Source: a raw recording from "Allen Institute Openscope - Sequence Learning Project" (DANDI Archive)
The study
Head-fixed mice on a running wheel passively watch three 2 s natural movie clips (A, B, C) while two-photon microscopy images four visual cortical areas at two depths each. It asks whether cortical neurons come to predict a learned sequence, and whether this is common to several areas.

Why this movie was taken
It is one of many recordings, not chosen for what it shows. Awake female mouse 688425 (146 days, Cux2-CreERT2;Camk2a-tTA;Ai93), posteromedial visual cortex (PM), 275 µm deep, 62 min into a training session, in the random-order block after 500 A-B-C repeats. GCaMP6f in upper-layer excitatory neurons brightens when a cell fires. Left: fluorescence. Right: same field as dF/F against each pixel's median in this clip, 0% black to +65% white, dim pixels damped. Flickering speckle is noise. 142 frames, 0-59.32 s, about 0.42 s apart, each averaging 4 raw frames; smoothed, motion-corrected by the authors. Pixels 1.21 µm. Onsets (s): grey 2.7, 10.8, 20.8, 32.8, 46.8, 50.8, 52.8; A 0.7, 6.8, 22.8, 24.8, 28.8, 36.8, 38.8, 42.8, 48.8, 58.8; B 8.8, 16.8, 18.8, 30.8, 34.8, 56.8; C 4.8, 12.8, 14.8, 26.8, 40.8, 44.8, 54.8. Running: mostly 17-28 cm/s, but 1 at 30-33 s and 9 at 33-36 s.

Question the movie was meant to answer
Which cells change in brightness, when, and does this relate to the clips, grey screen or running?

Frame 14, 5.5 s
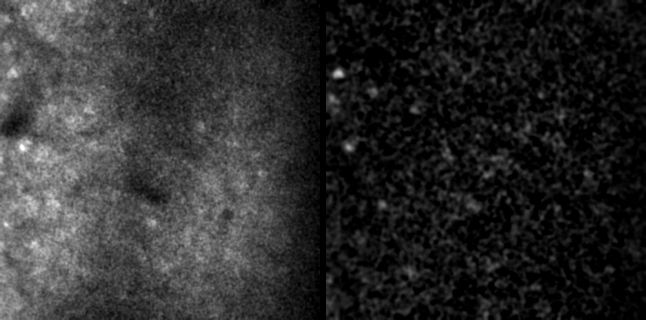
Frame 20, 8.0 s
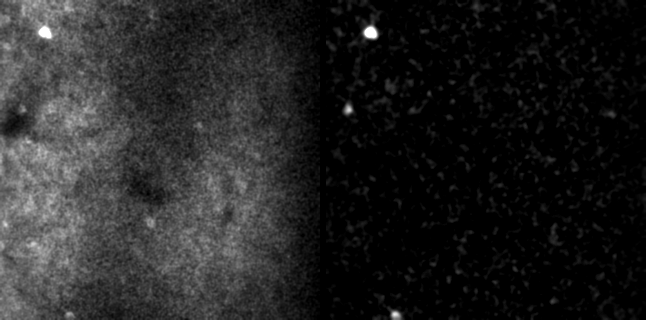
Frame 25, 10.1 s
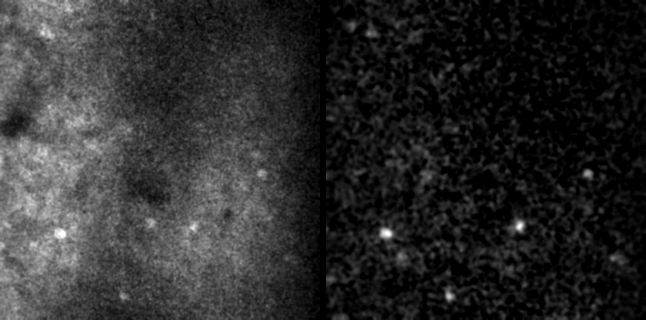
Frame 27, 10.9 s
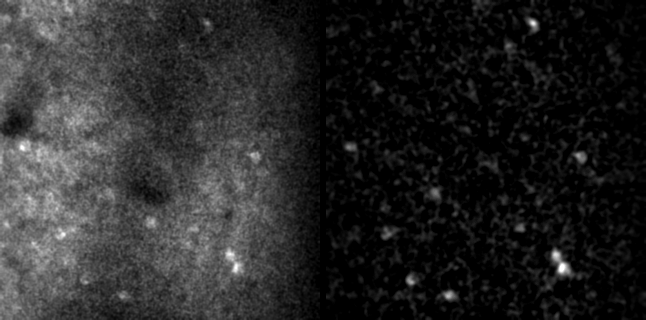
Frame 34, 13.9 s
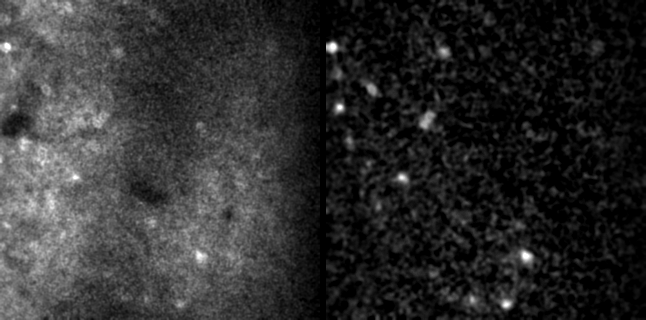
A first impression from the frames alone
The ensemble recruited by clip C turned over within one minute. Frames: early C clips share scattered upper cells and one left-edge neuron about 1.1 s in (5.9, 13.9 s, weakly 16.0 s). Late C clips recruit another left-edge neuron at a similar phase (42.1, 56.0 s) and the soma below the central gap (42.1, 45.9, 56.0 s). My earlier comparison gave correlations of 0.2-0.4 among the first three C clips, little between these and the last three, and similarity again among the last three. A was steadier, with 6.8 and 38.8 s still alike. Known: representational drift is usually described over days, and behavioural state can mimic it. Inference: a clip-selective switch after heavy training would be more interesting than a global state change, but grey responses changed too, so a state change remains likely.

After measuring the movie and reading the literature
Same movie clip, two different brain cell groups
Within one minute, 12 of the 15 cells that reliably answered a 2-second clip fell silent to it and other cells answered instead, but the blank screen's cells changed as well, so this looks more like a shift in gaze or arousal than something learned about that clip, although the cause could not be tested.

The cause is not tested: no eye or pupil trace is available here. A single state acting on all clips was tested and was not demonstrated: change points fitted on the other stimuli predicted C and grey, but not A or B.

What is seen is solid. Of 158 active spots, 15 reliably answered early clip C and 8 late C, with 2 in common; 12 of the 15 were silent in every late C trial. Trial correlations are 0.36-0.49 among early C, 0.28-0.33 among late C and about zero between. The early set is spread over many cells; the late set depends on a few, and the soma below the gap also fires in grey, A and B.

The change was not confined to C. Grey lost all 6 of its reliable early cells and gained 4 others. A was mixed: 28.8 and 42.8 s pair together while 36.8 and 38.8 s keep the earlier pattern; B shows no trend. Three change points fit better than one (nested p = 0.007), hinting at return, but C's own early set did not return before the clip ended.

The same mouse on another day gives the clearest case. Clip B used 10 reliable cells in one period and 13 in another, none shared, and 9 of 10 cells of the first ensemble were reliable again later. That exchange was reversible; it came in a slow-running spell but ended before running sped up. This is 1 of 5 other movies. Still recordings from this mouse showed no significant overall split, but a nested test there also gave p = 0.007, so that control is not clean. Two other movies could not test it, and one gave only a weak split.

Averaging four frames and smoothing cannot swap cells between trials; the per-pixel median baseline would hide cells active throughout, not create trial-specific ones, and the effect is present in the fluorescence panel. The one-minute excerpt does matter: it gives few trials and can make one stretch look like a switch. Shift, brightness, saturation and static structure show no focus step.

I favour gaze or arousal (about 0.6) over stimulus history (about 0.15), a lasting change (about 0.1) or a change confined to C (about 0.05). Stimulus history remains open, since two matching pairs share the run A-A-C-A, though C at 54.8 s argues against it.

The nearest work opened is PMC9481246: behaviour-linked changes in movie representations over hours. What remains new is speed and completeness, in one mouse. The dataset record says nothing on it. The deciding test is to regress trial similarity on eye position, pupil and clip history over the whole random block, in all planes.

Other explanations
1. Stimulus history, about 0.15. For: C 26.8/C 40.8 and A 28.8/A 42.8 share the history A-A-C-A and match in pairs; same-preceding C pairs 0.22 versus 0.08 (n = 6, 14). Against: C 54.8 follows grey like C 4.8 and 12.8 yet joins late C (0.33, 0.29), not early (0.04, 0.01).
2. Lasting change at about 40.8 s, about 0.1 in this movie. For: r = 0.53, p = 0.002; grey fits. Against: C 26.8 s is already late-type; A 36.8-38.8 s still early-type; nested test p = 0.007. Irreversibility cannot be excluded for C here: early C never returned before the clip ended.
3. Drift or learning confined to C, about 0.05: grey changed too.
4. Running alone, about 0.05: similar speeds in early and late C; in rec_16015342 the first ensemble returns before running picks up.
5. Focus or motion, about 0.03: xy shift at most 0.15 px, early-late static correlation 0.86-0.87 as within early. In rec_16015342 background correlation is about 0.01 lower across periods.
6. Chance firing, about 0.02 for the early set, higher for the few-cell late set.
7. Wrong labels: unlikely, same-label 0.13 versus different-label -0.02.

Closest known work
Nearest, PMC9481246 (opened; Sadeh & Clopath 2022): repeats of a natural movie in mouse visual areas; block structure in similarity, much of it following pupil and running; captions say eye-position shifts are plotted. Same: apparent drift tied to behaviour. Differs: Neuropixels, two blocks over hours, graded similarity. Left as new: near-complete exchange within tens of seconds in imaged PM cells, reversed in one movie, one mouse.
PMC11839951 (opened; Akella 2025): states of about 1.5 s dwell alter movie encoding. Differs: LFP-defined; no ensemble exchange in the passages read.
PMC8397766 (opened): V1 movie drift over weeks; eye and pupil judged insufficient. Differs in timescale.
PMC8397750 (opened): episodic V1 movie responses, gain unstable over weeks.
PMC13370985 (abstract only): human gaze changes and drift. PMC10506534 (abstract only): saccade responses in Allen mice.

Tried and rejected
- Held-out stimuli: A and B in the main movie, and B and C in rec_16015342, not predicted by change points fitted on the rest. Two held-out lines (main B with two changes, rec_16015342 B with three) returned no between-state pairs and are void; one A count in a check had a repeated onset and is not used.
- rec_16015312 as a clean negative: weakened by its nested p = 0.007.
- Retinotopic shift: centroids did not move consistently (at most 1.8 null SD). Weak test, gaze not excluded.
- Early C pattern elsewhere in time: found only around early C.
- Previous stimulus as sole cause: fails for C 54.8 and A 6.8 s.
- Common slow decay: none in B.
- Focus, motion, bleaching, saturation: nothing of sufficient size.

